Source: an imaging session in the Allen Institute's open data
# One picture raises most inhibitory neurons in a patch of visual cortex, even while it is off the screen

In this mouse, half of the inhibitory neurons recorded in primary visual cortex were most active under the same one of eight photographs. They responded only weakly to its flashes. Their activity instead swelled over about five seconds and stayed high, through the grey gaps between flashes, for as long as that photograph kept returning. A smaller group of inhibitory cells did the opposite. When the pictures stopped at the end of the hour, the two groups parted in the same way, as if the favourite photograph had been a step towards seeing nothing.

The mouse also supplied a second comparison. It performed its task well for 27 minutes and then abruptly quit, while the pictures continued. At comparable running, the cells' flash responses shrank by about a fifth, but their pattern of activity survived.

## The circuit and the experiment

Cortical inhibitory neurons come in several families. Parvalbumin (PV) cells inhibit the cell bodies of excitatory neurons. Somatostatin (SST) cells inhibit their dendrites, and also other inhibitory cells. Vasoactive intestinal peptide (VIP) cells mainly inhibit SST cells, and layer 1 holds further types. Because these cells inhibit one another, a stimulus that drives one family can silence another. In mouse visual cortex, SST cells prefer high contrast, whereas VIP cells prefer low contrast and are suppressed by strong stimuli (Millman et al., 2020, eLife).

Here a four-month-old female mouse carried the calcium indicator jGCaMP8s in inhibitory neurons of all families. They were recorded together but cannot be told apart, so every family name attached to a result below is a guess. Eight planes, each 400 µm wide and between 36 and 304 µm deep, were imaged about 11 times a second. This account covers 442 cell bodies lying clear of the image edges. Activity is given in units of each cell's own standard deviation over the session (SD).

The mouse was at the training stage of a change detection task that introduces natural photographs; how familiar they already were is unknown. One picture flashed for 250 ms every 750 ms, with grey in between, until another replaced it, typically after 11 seconds. Licking at a change earned water. The hour held 4,797 flashes and 242 changes, 14 of which came with a free drop. No flashes were deliberately omitted. The mouse was free to run on a disc, and usually did. Pictures are named here by their catalogue numbers.

## 1. One picture sets a high background in seven cells out of ten

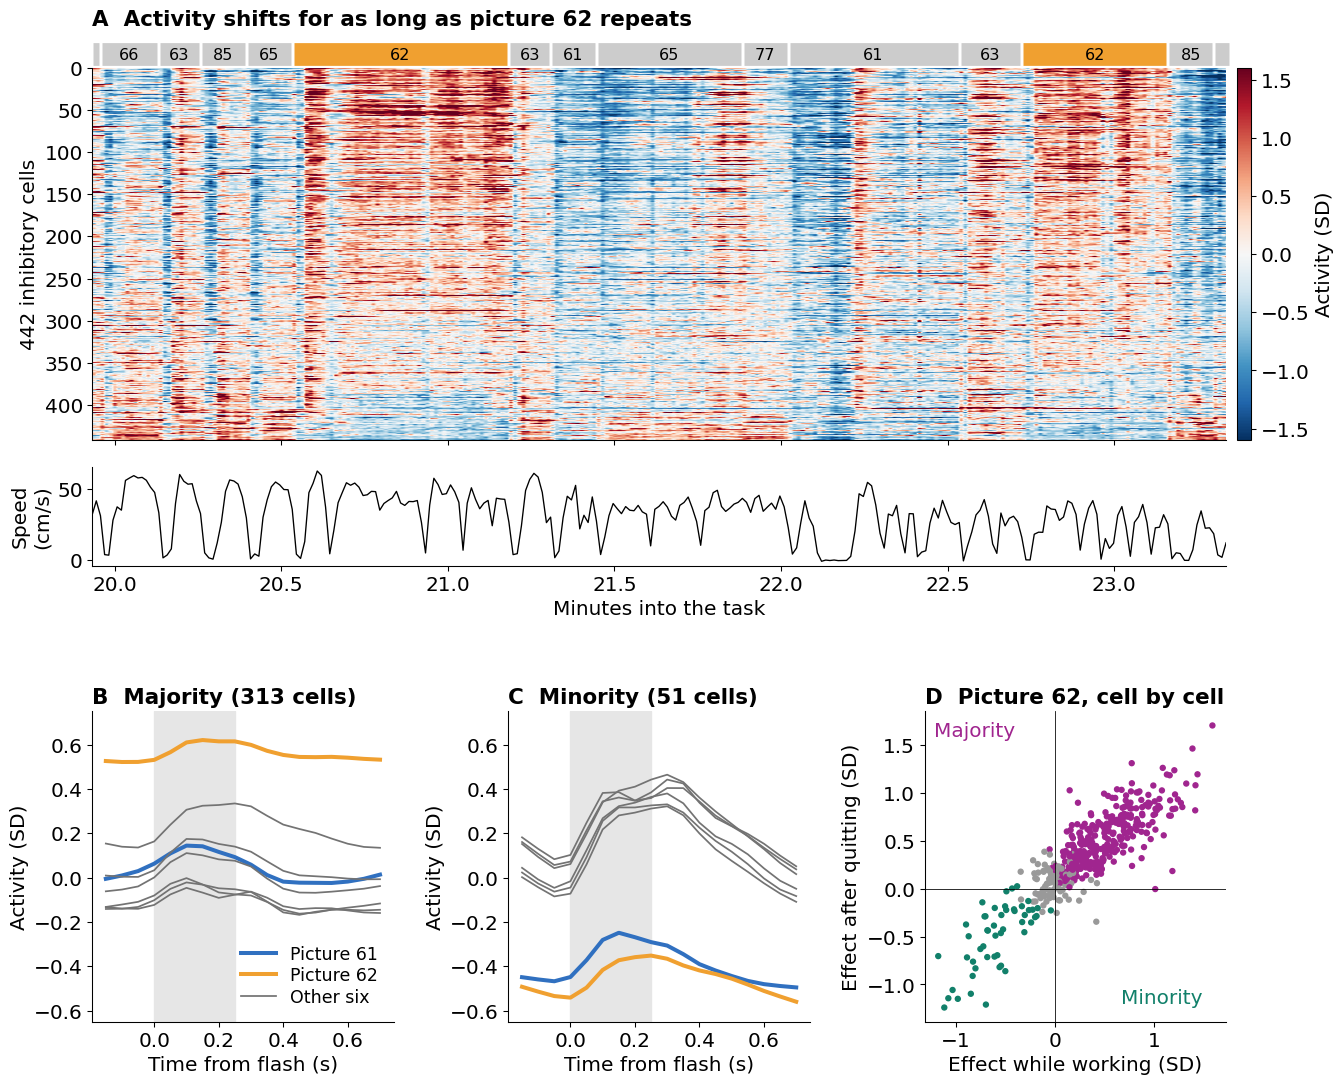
*A: about three minutes of activity, with the current picture marked above. Cells are ordered by how picture 62 affected them in the other half of the session. B, C: average activity around repeated flashes (grey band) during running. D: each cell's shift under picture 62 in the two halves.*

An even division would give each picture about 55 cells. Picture 62 was the best picture for 229 of the 442. With running, licking and slow drift accounted for, it raised 313 cells (71%) above their level under the other pictures. I call these the majority. Their typical fluorescence went from 13% to 26% above baseline. Shuffling the picture labels a thousand times never produced more than 73 such cells. The effect was strongest near the surface, averaging 0.49 SD over all cells in the top three planes and 0.19 SD in the bottom three.

The majority's elevation was almost independent of what the screen showed at that instant. It measured 0.54 SD during the flash and 0.57 SD at the end of the grey gap (panel B). The brief response to each flash of picture 62 was in fact among the weakest, 0.10 SD across all cells against 0.20 SD for picture 63. That picture evoked the largest flash response, yet came only second in the activity it sustained.

The effect was dependable. Of the cells it raised while the mouse worked, 99% were raised again after it quit, and the size of the shift correlated at 0.88 between halves (panel D). Running and licking did not explain it. The mouse ran at 33 cm/s under picture 62 and 31 cm/s under the others, and licked equally often. The elevation persisted, at 0.4–0.5 SD, when the mouse stood still. The surrounding mesh of fibres brightened too, but the cell bodies gained three times as much light, so theirs was not borrowed.

A sustained rise with little flash response suggests release from inhibition more than direct excitation. The next two findings bear on that idea.

## 2. A strongly visual minority falls first, and the majority follows slowly

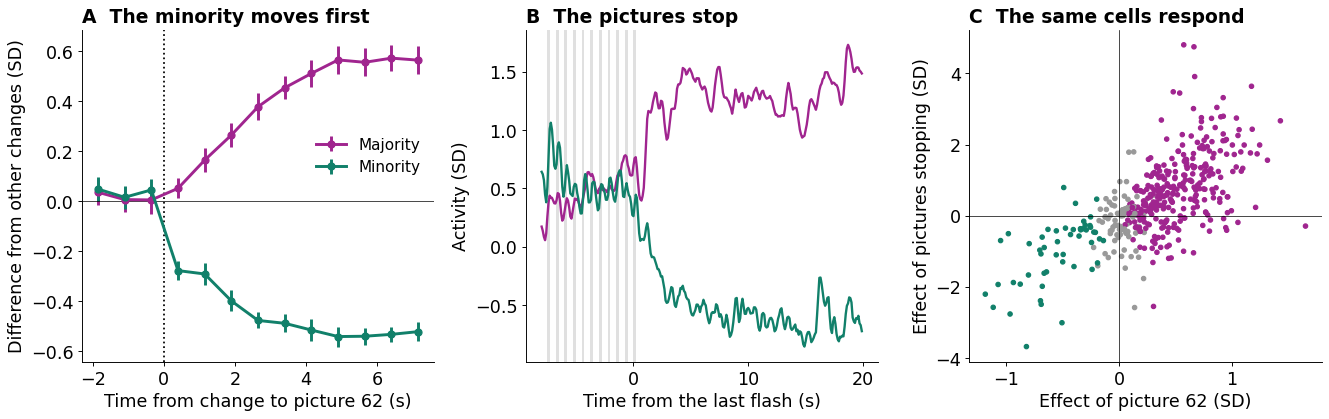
*A: the two groups after a change to picture 62, relative to other changes. B: the end of the session, with flashes in grey. C: each cell's response to picture 62 against its response to the end of the pictures.*

Picture 62 lowered 51 cells (12%), which I call the minority. Their typical fluorescence fell from 17% above baseline to 2%. These were strongly visual cells, with flash responses of 0.27 SD against 0.11 SD in the majority. They made up 16% of cells at 242–304 µm but only 6% at 36–112 µm. Six of the pictures kept them active, and two, 61 and 62, did not.

The groups moved at different speeds. After a change to picture 62, the minority completed 55% of its fall within the first flash and gap. The majority took 2.1 seconds to get halfway up (95% interval 1.4–2.7) and about five seconds to level off. It was still elevated after 15 seconds. The climb was similarly slow after the mouse had stopped pausing to drink. Nor was the indicator the limit, since the same cells could rise within half a second, as they did when the pictures ended.

My guess is that the minority are SST cells, driven by strong patterns in their part of the visual field, and that they hold the other inhibitory cells down. A picture that offers them little would let the others recover. Slow growth over seconds of stimulation is known in VIP and PV cells, while most SST cells decline (Heintz et al., 2022, Nature Communications). The majority probably spans several families, since VIP cells are only about a fifth of upper-layer inhibitory neurons (Mesik et al., 2015, Frontiers in Neural Circuits).

Picture 61 counts against a simple seesaw. It lowered the minority almost as much as picture 62 did (0.43 and 0.48 SD below its average across pictures), yet left the majority at its average. The minority's silence may permit the rise, but it is not sufficient. Picture 62 may add excitation, or remove inhibition from cells not recorded here.

With picture and running accounted for, the two groups also fluctuated together from flash to flash, with a correlation of +0.47. The remaining cells shared these swings, which probably reflect common input and say little about whether one group inhibits the other.

## 3. Ending the pictures resembles showing picture 62

Imaging continued for 20 seconds after the last flash, with the screen presumably blank. Within about half a second of the moment the next flash was due, the majority jumped, and it stayed an average of 0.78 SD above its preceding level. Of its 313 cells, 249 rose. The minority sank by 1.03 SD, with 48 of 51 cells falling. Across all cells, the response to picture 62 predicted the response to this ending with a correlation of 0.67.

Average inhibitory activity was higher in this empty period than in any equally long stretch of the task. Running cannot account for that, because the mouse slowed from 45 to 31 cm/s.

VIP cells in this task are known to be suppressed by familiar pictures and to climb when a flash is omitted (Garrett et al., 2020, eLife). One reading is that a much broader population behaves in a related way, and that picture 62 is the one that suppresses it least. The ending happened only once, however, about seven seconds after a change to picture 63 and a free drop of water.

In the seconds before the first flash of the session, the minority was also low. The majority's level then is uncertain, because its fluorescence faded over the opening minutes. Depending on how that fading is allowed for, it was either not raised or raised nearly as much as by picture 62. The final surge may therefore be these cells' normal state before an empty screen, a rebound from an hour of stimulation, or a reaction to the broken rhythm.

## 4. The climb before each flash outlasts the mouse's interest

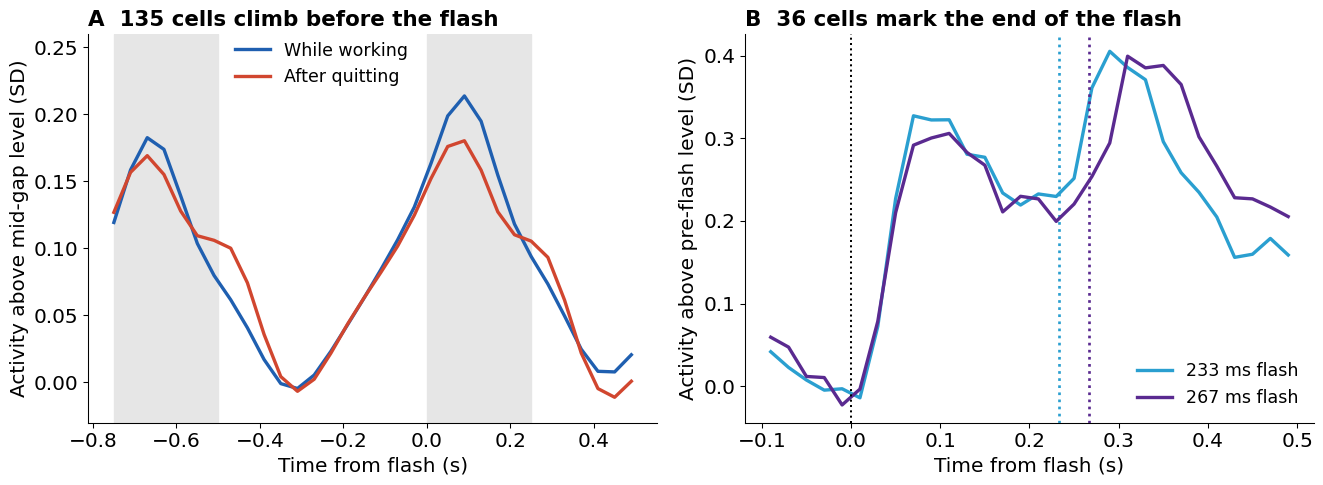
*A: cells that climb through the gap, during steady running in each half of the session. B: cells with a second peak, for slightly short and slightly long flashes. Dotted lines mark the start and the two endings.*

In 135 cells (31%), activity turned upward about 300 ms before each flash and kept climbing until just after it arrived. In about two thirds of them this was clear even without subtracting the light of surrounding fibres, which fades through the gap. Climbing cells were commonest near the surface, at 43% of cells in the top three planes against 25% in the bottom three. Of the 135, 113 belonged to the majority and only five to the minority. They resemble the ramping VIP cells described by Garrett and colleagues.

The climb looks like anticipation, and the working mouse did keep time with the flashes. Its running speed swung by 6.8 cm/s in every cycle, with the slowest point about 240 ms after the picture appeared, as though it were preparing to stop and lick. After it quit, that swing shrank to 1.7 cm/s. The cells' climb stayed the same, at 0.11 SD in both halves. It continued at about half that size when the mouse stood still.

The climb therefore needs neither readiness to respond nor rhythmic movement. Its size did depend on which picture was repeating, ranging from 0.04 to 0.17 SD. The simplest mechanism is recovery from the inhibition left by the previous flash. With a fixed rhythm, though, recovery cannot be separated from an automatic prediction of the next one.

## 5. Some cells signal that the picture has gone

Most cells (321, or 73%) rose at the start of a flash, and 32 fell. In 36 cells (8%), a distinct second peak came about 60 ms after the picture vanished. This peak was found in 29% of the minority but only 5% of the majority.

A second peak could be a delayed echo of the onset. An accident of the display settles the matter: 531 flashes ended one screen frame early and 574 ended one frame late, a difference of 33 ms. The second peak moved by 34 ms (95% interval 29–39), while the first did not move. These cells respond to the disappearance itself. They probably pool excitation from neurons that prefer opposite changes in local brightness, and so supply inhibition at both edges of a flash.

## 6. Changes still stand out when the mouse ignores them

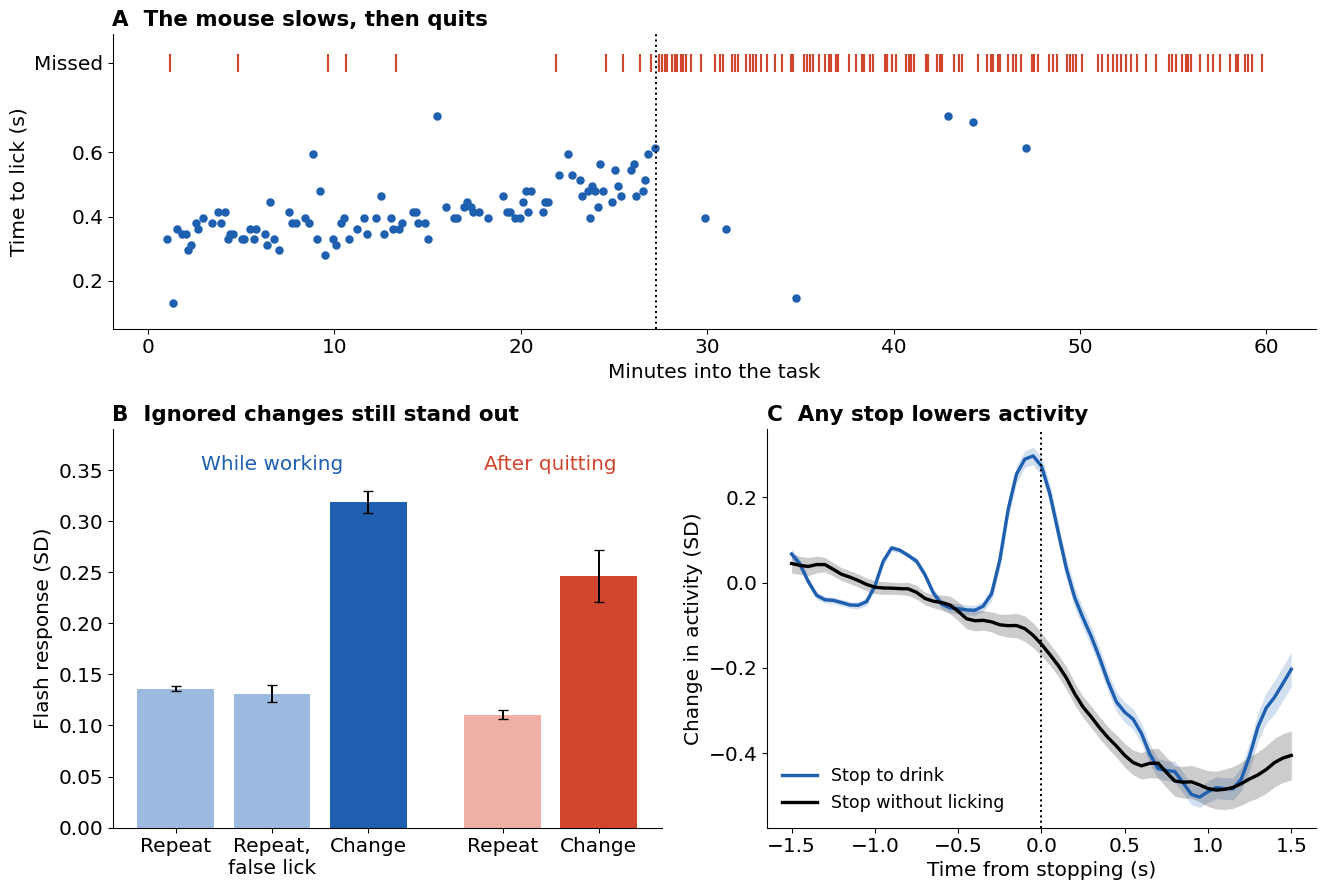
*A: the mouse's response to each change. B: average response of all cells to a flash, when the mouse had been running steadily. C: average activity around stops. The blue peak just before stopping is the response to the changed picture.*

In the first 27 minutes the mouse caught 102 of 112 changes and licked on only 1 of 15 sham changes. Its reaction time lengthened from 0.35 to 0.49 seconds. Then, having received about 1 ml of water, it quit, and caught just 6 of the remaining 116. Satiety is the likely reason, since it now left even free drops waiting for seconds. It still ran much of the time and touched the spout 37 times a minute, against 59 before, but with little relation to the pictures.

While the mouse worked and ran steadily, a changed picture evoked 2.3 times the response of a repeated one (0.32 against 0.14 SD), and 249 cells showed a reliable excess. After it quit, the ratio was 2.2 (0.25 against 0.11 SD; 95% interval about 1.7–2.7), from the 25 ignored changes that came during comparable running. The excess was not preparation to lick: when the working mouse licked by mistake at a repeat, the cells gave an ordinary repeat response of 0.13 SD. In the few clean cases available, the excess was gone by the second flash. That fits rapid, picture-specific adaptation of the excitatory input.

Quitting did coincide with a loss. Over all changes the response nearly halved, to 0.18 SD, largely because the mouse now often slowed or stood still. At comparable running, responses to both changes and repeats were about a fifth smaller, or about 14% smaller when the mouse also kept running steadily through the flash. Picture for picture, repeat responses held steady while it worked and stepped down around the time it quit, which suggests a change of state more than gradual adaptation. Still, a fall in performance from 91% to 5% left most of the change signal in the running mouse. Whatever stopped it from acting probably lies beyond these cells.

## 7. Stopping matters more than reward

Running raised 397 cells (90%) and lowered eight. The average difference from standing still was 0.63 SD, and it grew with depth, from 0.47 SD in the top three planes to 0.80 SD in the bottom three. Standing still also cut the flash response by half or more. Both the majority and the minority rose with running, so the opposition under picture 62 is unlike a general change in arousal. This agrees with reports that running raises VIP, SST and PV activity alike during visual stimulation (Pakan et al., 2016, eLife). Shared excitation and neuromodulators such as acetylcholine are the likely causes.

Because this mouse braked to drink, rewards were followed by a broad fall in inhibitory activity. The fall measured 0.43 SD over 66 stops to drink. It measured 0.45 SD over 46 stops with no lick or reward, most of them after quitting. The stop is enough to explain it.

Twenty-eight cells went the other way during drinking stops, 16 of them in the top three planes, although they fell at stops without licking. VIP cells are known to respond to reward across the cortex (Szadai et al., 2022, eLife), but this group did not need water. It rose about as much, roughly 0.2 SD, when the working mouse stopped and licked in vain. It may follow the act of licking, or merely a slight shift of the brain, which cells at the image edges suggest occurred at these moments.

## What the session leaves open

Almost no recorded cell was indifferent to the screen. Twenty-five cells, generally dim ones, had no detectable response timed to the flashes, yet 24 of them changed their sustained level with the picture. A search for flash responses alone would have called them non-visual. Truly silent cells may never have been detected.

The tissue drifted over the hour, and 36 cells changed in brightness more than twofold. The deep cells brightened by a typical 38%, which I cannot assign to biology. Drift cannot explain the differences between pictures, which alternated throughout, but it could affect response sizes before and after quitting. A handful of cells may have been counted twice in neighbouring planes, too few to matter.

This is one patch of cortex in one mouse. Neither the photographs nor pupil measurements were available, so what makes picture 62 special is unknown, and a slow change in pupil size could contribute. If it merely happens to be bland at the spot these cells view, another patch should favour another picture. What the session does show is that the inhibitory population meets each flash in a state set by the last several seconds of viewing, and that it goes on doing so when the animal has stopped using the pictures.

